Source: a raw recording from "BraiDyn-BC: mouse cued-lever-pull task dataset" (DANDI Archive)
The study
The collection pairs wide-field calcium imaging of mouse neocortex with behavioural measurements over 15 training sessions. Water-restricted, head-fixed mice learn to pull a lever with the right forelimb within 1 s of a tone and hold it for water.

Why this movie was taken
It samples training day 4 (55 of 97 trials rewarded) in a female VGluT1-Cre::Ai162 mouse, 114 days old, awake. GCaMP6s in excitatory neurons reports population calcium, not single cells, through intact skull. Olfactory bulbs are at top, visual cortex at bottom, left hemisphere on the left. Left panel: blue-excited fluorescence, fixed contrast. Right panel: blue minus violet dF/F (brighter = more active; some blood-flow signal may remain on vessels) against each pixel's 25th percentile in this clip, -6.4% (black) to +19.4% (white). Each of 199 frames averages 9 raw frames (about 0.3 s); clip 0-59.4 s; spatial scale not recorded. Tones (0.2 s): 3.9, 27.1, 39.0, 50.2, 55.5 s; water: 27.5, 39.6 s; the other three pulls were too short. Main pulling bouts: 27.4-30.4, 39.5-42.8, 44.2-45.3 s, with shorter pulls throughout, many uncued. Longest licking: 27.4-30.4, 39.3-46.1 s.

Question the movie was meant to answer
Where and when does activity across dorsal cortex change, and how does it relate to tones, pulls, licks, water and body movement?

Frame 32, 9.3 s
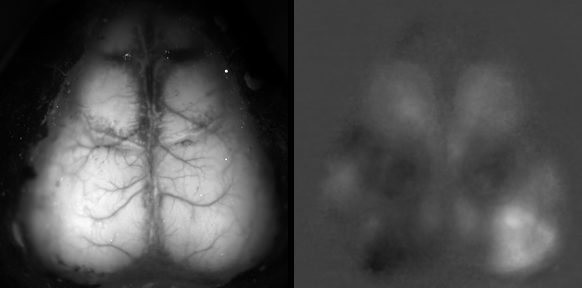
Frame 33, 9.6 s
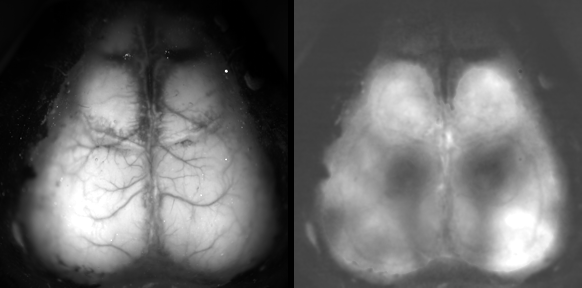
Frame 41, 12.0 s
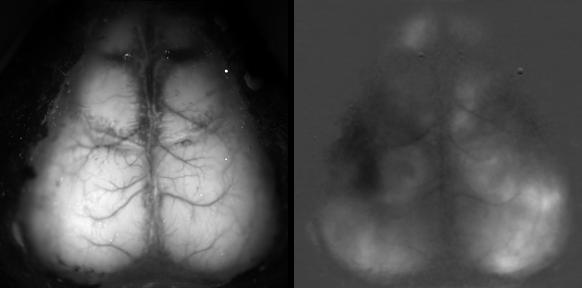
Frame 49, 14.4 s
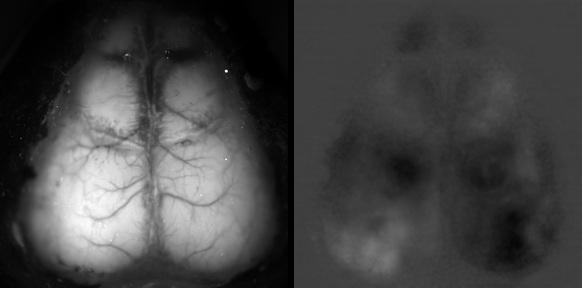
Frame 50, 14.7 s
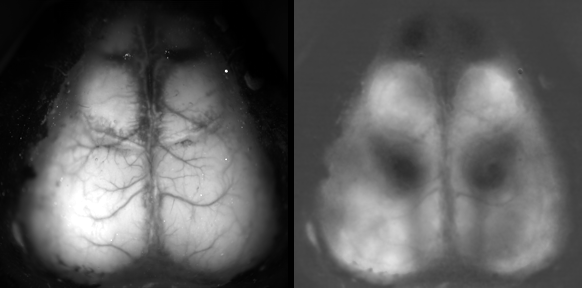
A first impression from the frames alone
Visual cortex, sometimes on one side only, activates just before several cortex-wide surges. Seen: right visual cortex is bright at 9.3 s before the surge at 9.6 s. Left visual cortex rebounds at 14.4 s before 14.7 s. Both sides are active at 24.0 s before frontal cortex joins at 24.3 s, and at 36.0 s before 36.3 s. Compact posterior visual foci at 49.2 s precede the state of 49.8-50.1 s. The early side stays the brighter one during the surges of 9.6 and 14.7 s. The notes treat the one-sided visual events and the surges as separate. Inference: posterior activity may herald a shared arousal or eye/face movement event that then spreads or is broadcast forward. Counterexample: visual cortex was low at 17.7 s before the 18.0 s surge. Five picked events could be chance, because visual cortex is often active.

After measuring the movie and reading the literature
Visual cortex brightens before some cortex-wide surges
In this one-minute clip of one mouse, visual cortex, sometimes on one side, began to brighten one frame (0.3 s) before 4 of 5 detected frontal surges, but only two of the five pass a strict test, and none of five other clips shows the order reliably.

The decisive test, surge onsets at 30 Hz over a whole session with eye and face video, could not be run. What follows rests on 0.3 s frames.

Seen: in this clip, 4 of 5 detected frontal surges follow a rise of visual cortex in the previous frame (chance about 1 of 5; p=0.005, post hoc because the movie was chosen for the pattern). Left visual cortex leads at 14.4 s and both sides at 24.0 s, too strongly for averaging to explain. Right visual cortex is already climbing at 9.0 s. At 36.0 s one onset falling inside the nine-frame average could give the apparent lead. If frontal cortex must not yet be rising, the count falls to 2 of 5 (p=0.052). One surge, at 17.7 s, is frontal first. Motion, blood flow and baseline choice do not explain the order.

It does not replicate. The other five movies give 9 of 39 surges against 6 expected (p=0.12), and none passes alone. The same mouse's two other movies reach p=0.03 at one of three thresholds; on day 13 the visual rise rate, but not the count, is raised.

Prediction is weak. In other movies 2 of 27 visual-only rises are followed by a surge in the next frame. In the main movie 2 of 7 are, more than the 0.2 expected (p=0.026), which favours the first reader, though it fades over two and three frames (p=0.052, 0.105).

My preferred reading, about 50%, is overlap: local visual transients, and bilateral surges that in task movies tend to start near pulls and licks (p=0.005-0.08). The early side stays brighter largely because its lead is carried over: left and right increments correlate 0.95 over 44 surges, and asymmetry persists as between ordinary frames. A simple uniform added surge is not supported: the three regions agree within 40% in only 14 of 44 surges. Independence of the two activities is inferred.

The nearest paper I opened, PMC6510533, reports bilateral fluctuations adding linearly to unilateral visual responses, with monocular visual cortex least bilateral. Only the spontaneous timing in one clip would be new. PMC9671502 found visual cortex the least early area before self-initiated pulls, and bout-aligned averages here show no visual lead. The source passages read do not report the lead; a caption describes pull-aligned maps in 333 ms bins.

Cause is untested. An eye or face event in this mouse (about 25%), chance with binning (about 12%) and a fast forward wave (about 8%) remain possible. The ordering is real in these frames for some surges; that visual cortex heralds or drives surges is not shown.

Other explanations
1. Shared arousal, eye or face event reaching visual cortex first, about 25%. Untested (no video). For: lead strongest in visual cortex in main; 4/5 main surges near a pull or lick onset; saccade-related V1 input is known (PMC9534749, abstract only). Against: bout-aligned averages show no visual lead over frontal cortex in any of 5 task movies; 0/12 rest surges near recorded pulls; PMC9653484 found no link between eye movement and its occipital component in wakefulness.
2. Chance plus choice of movie and 0.3 s binning, about 12%. For: 5 surges, post hoc choice, strict count only 2/5 (p=0.052), 36.3 s and part of 9.6 s explicable by binning. Against: 14.7 and 24.3 s are too large for binning (frontal had covered -13% and 8% of its rise).
3. Posterior-to-anterior propagation, about 8%. For: a V-to-M motif is known towards awakening (PMC5401891); derivative cross-correlation in main is lopsided (0.22 with vision one frame ahead, 0.04 behind), and in the day-7 mouse it peaks with vision ahead (0.29 against 0.10 at zero lag). Against: zero-lag peak (0.51) in main; no intermediate front; retrosplenial rise before surges not significant (p=0.12, 0.27). A fast wave cannot be excluded.
4. Trait of this mouse, about 4%. For: large visual transients in its 3 movies. Against: no clear lead at rest; source reports no aberrant brief large events.
5. Motion, blood flow or display, about 1%. Blue-only traces agree; shift under 0.05 px.

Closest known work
PMC6510533 (opened, passages; nearest): wide-field voltage and calcium imaging in a visual task. Ongoing activity is mostly bilateral, least so in monocular V1, and bilateral fluctuations add linearly to unilateral visual responses. Same: one-sided visual activity under a bilateral fluctuation. Differs: unilateral activity was stimulus-evoked; no surge-onset alignment in what I read. Left as new: only the spontaneous timing, 4/5 surges in one clip of one mouse, unreplicated.
PMC5401891 (opened, passages): visual-to-motor global wave motif grows commoner towards awakening. Differs: voltage, anaesthesia or sedation.
PMC9671502 (opened, passages): self-initiated lever pulls; pre-pull activity widespread, limb cortex most informative, visual cortex least early. Differs: aligned to pulls.
PMC9653484 (opened, passages): occipital and retrosplenial activation in REM sleep, linked to eye movements there but not in wakefulness. Differs: sleep.
PMC5604087 (opened, passages): interictal-like events in some GCaMP6 lines, mostly anterolateral, often absent from visual cortex. Differs: no visual lead.
PMC9534749, PMC10506534 (abstracts only): saccade responses in mouse visual cortex.

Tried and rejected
Surges from all non-visual cortex instead of frontal cortex: same conclusion. Visual level before surges: not raised in any movie. Reverse test in main (frontal rise before visual onset, 1.5 SD): 2/8, p=0.22. Strict lead, 1-3 frame prediction, increment uniformity and binning checks: they weakened both the herald claim and my own additive reading, so its probability was lowered from 65% to 50%. The first draft said only one surge (24.3 s) broke the uniform increment; 17.7-18.0 s does too, and so do 30 of 44 surges overall. Sub-frame timing not attempted: 0.3 s frames and slow GCaMP6s do not allow it.

